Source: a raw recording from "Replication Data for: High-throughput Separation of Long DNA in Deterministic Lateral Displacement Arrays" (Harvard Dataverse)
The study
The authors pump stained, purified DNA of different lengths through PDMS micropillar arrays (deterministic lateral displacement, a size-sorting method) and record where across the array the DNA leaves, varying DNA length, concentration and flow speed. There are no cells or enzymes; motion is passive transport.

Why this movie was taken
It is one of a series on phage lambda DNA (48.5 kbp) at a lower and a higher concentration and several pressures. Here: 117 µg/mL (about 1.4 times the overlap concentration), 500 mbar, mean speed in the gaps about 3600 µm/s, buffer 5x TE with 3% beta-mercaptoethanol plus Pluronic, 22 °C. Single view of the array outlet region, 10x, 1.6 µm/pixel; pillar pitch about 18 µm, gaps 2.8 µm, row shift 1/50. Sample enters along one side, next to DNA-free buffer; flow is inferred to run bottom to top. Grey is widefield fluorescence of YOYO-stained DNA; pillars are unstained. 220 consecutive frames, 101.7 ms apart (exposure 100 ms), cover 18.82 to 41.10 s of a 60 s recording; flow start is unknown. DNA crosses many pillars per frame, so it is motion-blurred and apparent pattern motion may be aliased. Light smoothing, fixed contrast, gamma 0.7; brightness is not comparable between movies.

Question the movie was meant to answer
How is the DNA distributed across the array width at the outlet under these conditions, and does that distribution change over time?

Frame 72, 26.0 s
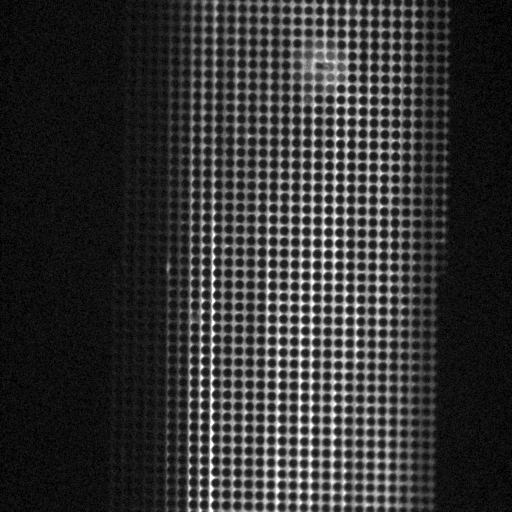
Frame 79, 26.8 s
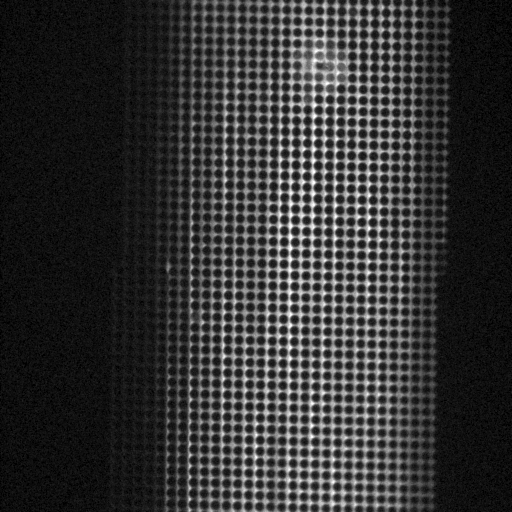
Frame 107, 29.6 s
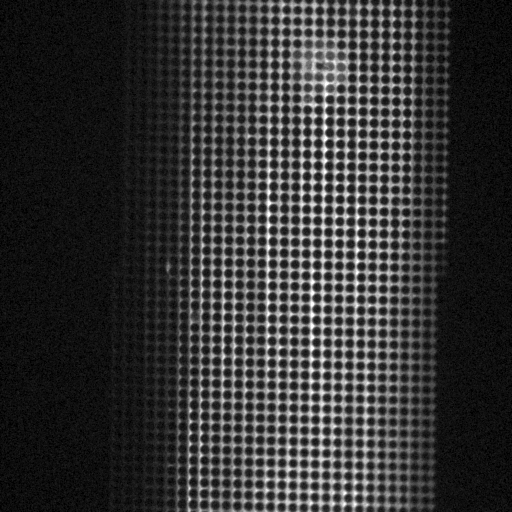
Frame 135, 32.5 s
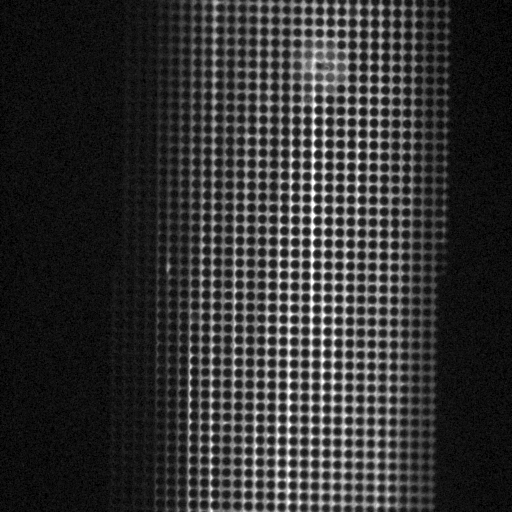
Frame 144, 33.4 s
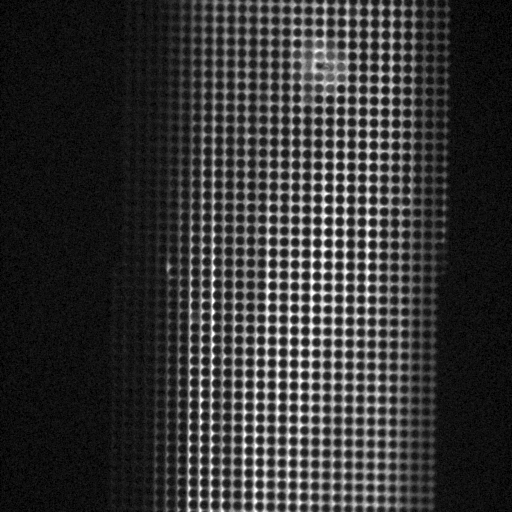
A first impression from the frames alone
One flank column is repeatedly chosen as a single-column DNA-rich lane, bordered by depleted neighbours. The same column, or one within a column of it, carries the sharp rich lane at about 18.8, 26.0-26.5, 28.3, 31.5-32.1, 35.9-36.3 and 38.9 s, although the visible liquid is replaced every half second. Random concentration waves should put flank lanes anywhere. A preferred column implies memory fixed to the device, such as an upstream obstruction, a wall step or the inlet junction, or a standing structure at the edge of the DNA-rich, more viscous stream. The depleted neighbours suggest that DNA is moved sideways upstream rather than simply fed in pulses. The location is seen; the cause is inference.

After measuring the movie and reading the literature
Concentrated DNA streaks stay in their own column
When concentrated DNA is pushed quickly through a sorting array of tiny pillars, bright streaks of DNA stay in their own column of gaps (20 of 22 columns measured in one movie), and one column swings between rich and poor more strongly than its nearest neighbours, though it does not clearly host more streaks and why it stands out is unknown.

The first reader saw one gap column repeatedly chosen as a DNA-rich lane, with depleted neighbours. The first part survives in a weaker form; the second does not.

Against it: column 9 hosts only 6 of 22 bright episodes in columns 7-13 in the lower band and 9 of 40 in the upper, little more than columns 8 or 10, and dim column 4 is at least as active. Column 9 is depleted as often as enriched. Its immediate neighbours are not depleted when it is rich: columns 7 and 8 rise and 10 and 11 stay flat. At 100 mbar other columns are the variable ones, and at 10 mbar the stream is steady. For it: column 9 has the largest fractional fluctuation among columns 7-13 in 4 of 4 half-by-band tests, about 0.20 against 0.13-0.15 next door, and 26 of 60 or 30 of 76 rich frames. Its lanes are longer and stronger rather than clearly more frequent. With columns 4-6 included the lower-band p rises to 0.04-0.08.

The firmer result is how the DNA travels. At 500 mbar the fluctuating pattern moves up at about 1.7 mm/s and, over 38 rows, matches best in the same column in 20 of 22 columns. In the dilute, faster movies it matches best one column over in 8 of 9 and 7 of 7 columns, as zigzag transport requires. So concentrated DNA is carried in bump mode here, in line with the displacement the paper reports, and each column keeps what it was given upstream. Lanes are not standing structures. This is shown for one movie: at 100 mbar only 6 of 16 columns behave so, in a weak test.

What feeds columns unevenly is untested. Elastic instability is the paper's explanation for fluctuations of longer DNA; applying it here is inference. A jump in mean brightness between columns 6 and 7 appears at all three pressures, so some column features are fixed to the device, but not demonstrably at column 9. Upstream imaging, a repeat at 500 mbar, a second device and a dye control are missing.

Exposure blur runs along columns and band averaging does not choose between them, so neither makes the locking. The 22 s excerpt could inflate the preference.

The nearest paper opened is the source. It has the displacement and concentration variation along the stream, but no column-resolved lanes in the passages read. Related work describes DNA waves and flow-direction synchrony. What is new is a modest, single-movie, column-by-column measurement: a new case of a known kind.

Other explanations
1. Chance in a short movie, for the column 9 preference: about 25%. For: 6 of 22 and 9 of 40 episodes are unremarkable, p reaches 0.08 when columns 4-6 are included, and the column was picked after viewing. Against: top CV among columns 7-13 in 4 of 4 half-by-band tests.

2. A fixed upstream obstruction or wall step feeding column 9: about 25%. For: the fixed 6-to-7 jump shows device-fixed features. Against: the favoured column differs at 100 mbar, and the visible ring and bright spot lie at other columns.

3. Sideways transfer from neighbours upstream: about 10%. Against: columns 7-8 rise with column 9, and 10-11 are flat. For: weak r=-0.20 with columns 10-13.

4. Standing structure in view: about 3%. Against: lanes travel with the same lag as other columns.

5. Static illumination or gap width: under 5%, because a static gain cannot raise fractional change. Added background light could lower CV in some columns, but it varies smoothly and column 9 exceeds both neighbours.

6. Frame, display or averaging artefact: under 3%. No repeated frames, stable mean, 0.05% saturated. The 100 ms exposure blurs along a column (about 10 rows), not across. Averaging along a band lengthens lanes but does not choose a column. The 22 s excerpt of a 60 s recording could inflate an apparent preference; it cannot create the locking.

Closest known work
Nearest: PMC9611613 (opened, source). Same: device, dataset, strong displacement at high concentration, concentration variation along the stream at high flow (T4 DNA). Left as new: single-column measurement for lambda DNA at 500 mbar, with fluctuations locked to columns in 20 of 22 against a one-column shift in the dilute movies. It follows from bump mode and is a modest addition.

PMC10603618 (opened, keyword passages): DNA waves in pillar arrays, with local direction differing from the bulk flow. Differs: large-scale waves, no favoured outlet column found in the passages read.

PMC10893274 (opened, keyword passages): shed blobs persist downstream, synchronised along the flow but not laterally, in sparse arrays; local arrangement sets streaks in disordered arrays. Differs: vortex shedding, other arrays. It cites De et al. 2017 on lane change in pillared microchannels (not opened).

PMC11506467 and PMC5827740 (search results only, not opened): DLD boundary correction; viscoelastic fluids in DLD.

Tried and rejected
Choosing frames by contrast with neighbours was dropped as circular: it builds in adjacent dips and sharpened the preference (32 of 78 frames, p=0.001). The brightness-only score is weaker. Removing a global mode changed little. No regular recurrence: autocorrelation of column 9 beyond 8 frames stays within about 0.2 in the values shown. At 100 mbar, lags 0-8 were uninformative; longer lags gave 0.28 same and 0.32 one over and 6 of 16 columns locked, so an earlier wider claim was narrowed to 500 mbar. 10 mbar is too steady to test. A first script failed on a type error and was rerun. Eight literature searches found no report of a favoured column.

